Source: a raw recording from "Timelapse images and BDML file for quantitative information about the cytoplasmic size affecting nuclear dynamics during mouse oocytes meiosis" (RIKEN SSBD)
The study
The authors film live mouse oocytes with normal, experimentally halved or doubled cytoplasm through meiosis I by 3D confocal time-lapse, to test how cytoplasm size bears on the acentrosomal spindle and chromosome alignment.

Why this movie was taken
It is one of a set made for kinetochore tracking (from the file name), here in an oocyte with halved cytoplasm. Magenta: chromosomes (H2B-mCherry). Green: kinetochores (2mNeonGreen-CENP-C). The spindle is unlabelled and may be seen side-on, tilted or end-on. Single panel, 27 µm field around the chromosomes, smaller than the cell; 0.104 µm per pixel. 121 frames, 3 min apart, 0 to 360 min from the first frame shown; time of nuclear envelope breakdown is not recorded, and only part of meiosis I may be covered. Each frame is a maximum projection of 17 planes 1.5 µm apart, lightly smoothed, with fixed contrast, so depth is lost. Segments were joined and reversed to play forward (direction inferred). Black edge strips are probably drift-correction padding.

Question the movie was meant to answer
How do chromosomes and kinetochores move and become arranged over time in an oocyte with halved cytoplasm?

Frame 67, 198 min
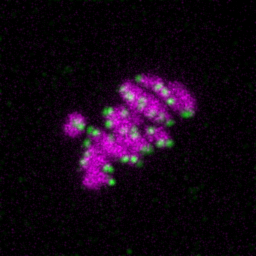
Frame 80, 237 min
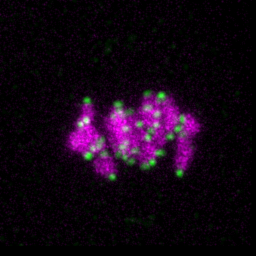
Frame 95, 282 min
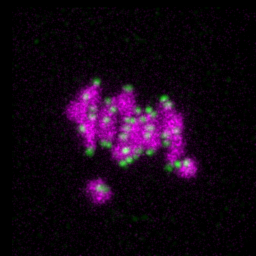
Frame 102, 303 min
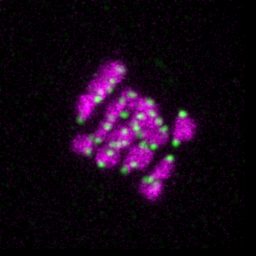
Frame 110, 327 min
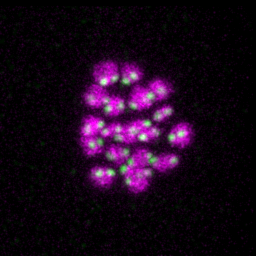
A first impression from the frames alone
Faint CENP-C-channel patches may mark the unlabelled spindle poles. Seen: very dim, diffuse patches recur in the CENP-C channel away from any chromatin. They lie below the plate near 237 min, above it at 246-276 min, on one or both sides at 282-297 min, and toward the upper right by 303-306 min, after the stretch axis has turned that way. By eye they sit roughly 8-10 µm from the array centre. Inference: because they lie along the stretch axis and seem to follow its turn, they could be pole-associated material (MTOC clusters, trapped vesicles or mitochondria, or weak reporter accumulation) rather than camera noise. If so, the recording contains a hidden readout of spindle axis and length, and could separate spindle rocking, tilt and plate loosening, which the notes could not. They are near the noise level, so confidence is moderate to low.

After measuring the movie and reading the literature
Faint kinetochore-label patches probably mark both spindle poles
In three of six mouse egg-cell recordings labelled only for chromosomes and kinetochores, the kinetochore colour also shows two very faint patches on opposite sides of the chromosomes, about 18 µm apart and lined up with the axis along which the chromosomes are stretched, so they probably sit at the poles of the otherwise invisible spindle.

The deciding tests for what these patches are, a pole marker in the same cell and an oocyte without the reporter, could not be run. What follows concerns position, which could be measured.

The first reader saw near-noise patches in the CENP-C channel and guessed that they mark the hidden spindle poles. The patches are real. With chromatin and kinetochores masked, the brightest remaining green site in frames 46-104 of the main movie lies a median 5.6° from the bivalent stretch axis, measured only in the chromosome channel, and within 20° in 98% of 59 frames; time-shifted axes give a mean of 56.6° instead of 6.7°. An unconstrained second peak sits a median 175° from the first. The pair turns 101° while the bivalent axis turns 111°. Both patches pass threshold in 82% of frames 49-104. They are not seen earlier, nor beside the plate after about frame 105; an axis tilting toward the viewer could explain the loss, but that is untested.

The pair is clear in 3 of 6 movies: the main one, halved L9 and the normal-cytoplasm control L24. Halving is thus not required, on the evidence of one normal oocyte. Co-rotation is shown in two of the three; L24 hardly turns, and its patches sit 13.5° off axis. The electrofusion control is suggestive but fails the pairing test. The doubled oocyte shows none, with sensitivity too low to count heavily; L10 shows none although bright injected pairs were always recovered.

Could processing have made this? Maximum projection can superpose material from different depths and shortens distances, so 18 µm is a projected separation, not spindle length. Averaging did not create the pair, which is visible in single frames, and random-rotation averages lose it. Smoothing, 8-bit fixed contrast and a cut-off floor may alter patch shape and hide a weaker spindle-wide signal. Drift correction moves whole frames and cannot rotate a pair.

I put pole position at about 90% in these three oocytes. What glows is open: CENP-C reporter on MTOC or pole material about 40%, pole-gathered vesicles or autofluorescence about 35%, poleward-carried or spindle-bound reporter about 15%.

The source paper could not be read. The nearest paper opened, PMC4507009, already derives the spindle axis from kinetochores and shows background-subtracted signal. What may be new is only the faint paired signal and hence pole positions. It is a modest, practical lead for low-background recordings, not an established property of CENP-C.

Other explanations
1. Camera noise or display scaling: excluded as the sole cause (<1%). Position follows an axis measured in another channel; time-shift control fails to reproduce it in the main movie and L9.
2. Chromatin halo, bleed-through or an outlying chromosome: about 3%. Magenta is not raised at patches in the main movie or L24 and its off-chromatin maximum lies across the axis. In L9 magenta at patches is slightly higher than control (+0.29 ± 0.16), not clearly different from zero. An outlying bivalent passes near one patch around frames 68-72 of the main movie.
3. Material fixed in the cytoplasm: about 3%. The pair turns with the bivalents in 2 movies. Rolling of the whole oocyte could turn both but does not explain their alignment.
4. Autofluorescent or reporter-filled vesicles, lysosomes, Golgi or mitochondria gathered at the poles: about 35%. Still pole-associated. Not testable without a reporter-free oocyte.
5. Reporter carried poleward from kinetochores, or weak binding to spindle microtubules, densest at poles: about 15%. No spindle-shaped haze was seen, but the display floor (about 70% zero background pixels) could hide it.

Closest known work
Nearest opened: PMC4507009, same laboratory, 2mEGFP-CENP-C with H2B-mCherry in mouse meiosis I. Same: reporter design and tracking; spindle axis and centre are already computed from kinetochore positions. Differs: no pole signal in the passages read, and its shown kinetochore signals are 'peak-enhanced and background-subtracted', which could hide one. Left as new: a faint paired signal at the presumed poles in the CENP-C channel, giving pole positions; the axis itself is not new.
PMC12457643 (opened): mNeonGreen-CEP192 MTOCs become enriched at the poles. Same two-pole behaviour; uses a true MTOC marker.
PMC4501430 (opened; abstract): Cep192-labelled MTOCs fragment and merge into two poles. Not CENP-C.
PMC8586017 (opened): CENP-V-GFP at centromeres, MTOCs, spindle and poles in mouse oocytes. A centromere-named protein at poles, but a different, microtubule-associated one.
PMC7253481 (opened): same laboratory, tdTomato-CENP-C; no pole signal in the passages read.
PMC12214816 (opened): cites the source; nothing on CENP-C at poles in the passages read.
PMC8024892 and PMC5716262: not available.
PMC4319955 (not opened; abstract): PLK1 at MTOCs and later kinetochores.

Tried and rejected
Results against or weakening the reading:
- EFcon: opposite-lag correlation about 0; both patches in 5% and at least one in 54% of frames. A wider radius raised this to 54% and 92%, but the plate mask shrinks the perpendicular windows, so it is confounded. Mask-free beyond 10.5 µm: 3.47 on axis, 2.52 at 75°, 58% within 20°, but opposite pairing only 32%. Suggestive only.
- Doubled L2: brightest site a median 35.7° from the axis, 32% within 20°; both patches in 3%. Weak negative: an injected pair of amplitude 6 was never recovered as a pair, amplitude 12 in 59%.
- L10: both in 3%, one in 29%; injected amplitude 6 recovered in 55%, amplitude 12 in 100%. A real absence at main-movie brightness; whether that reflects stage was not established.
- L24: patches sit a median 13.5° off the bivalent axis, and its time-shift null is weak (20.2° mean, minimum 17.4°, against 13.8°) because the axis hardly turns. I rely on opposition (91%) and the random-axis null.
- L9: no opposite pairing in frames 61-80 (-0.13), 0.44 in frames 81-104, 0.19 later. Deviation is 14.0° against a time-shift minimum of 31.2°.
- Separation does not grow steadily everywhere: L24 goes 17.6, 18.9, 20.0, then 17.7 µm.
- Early peripheral green haze near L24 chromosomes might be unsorted MTOCs but overlaps chromatin blur; not claimed.

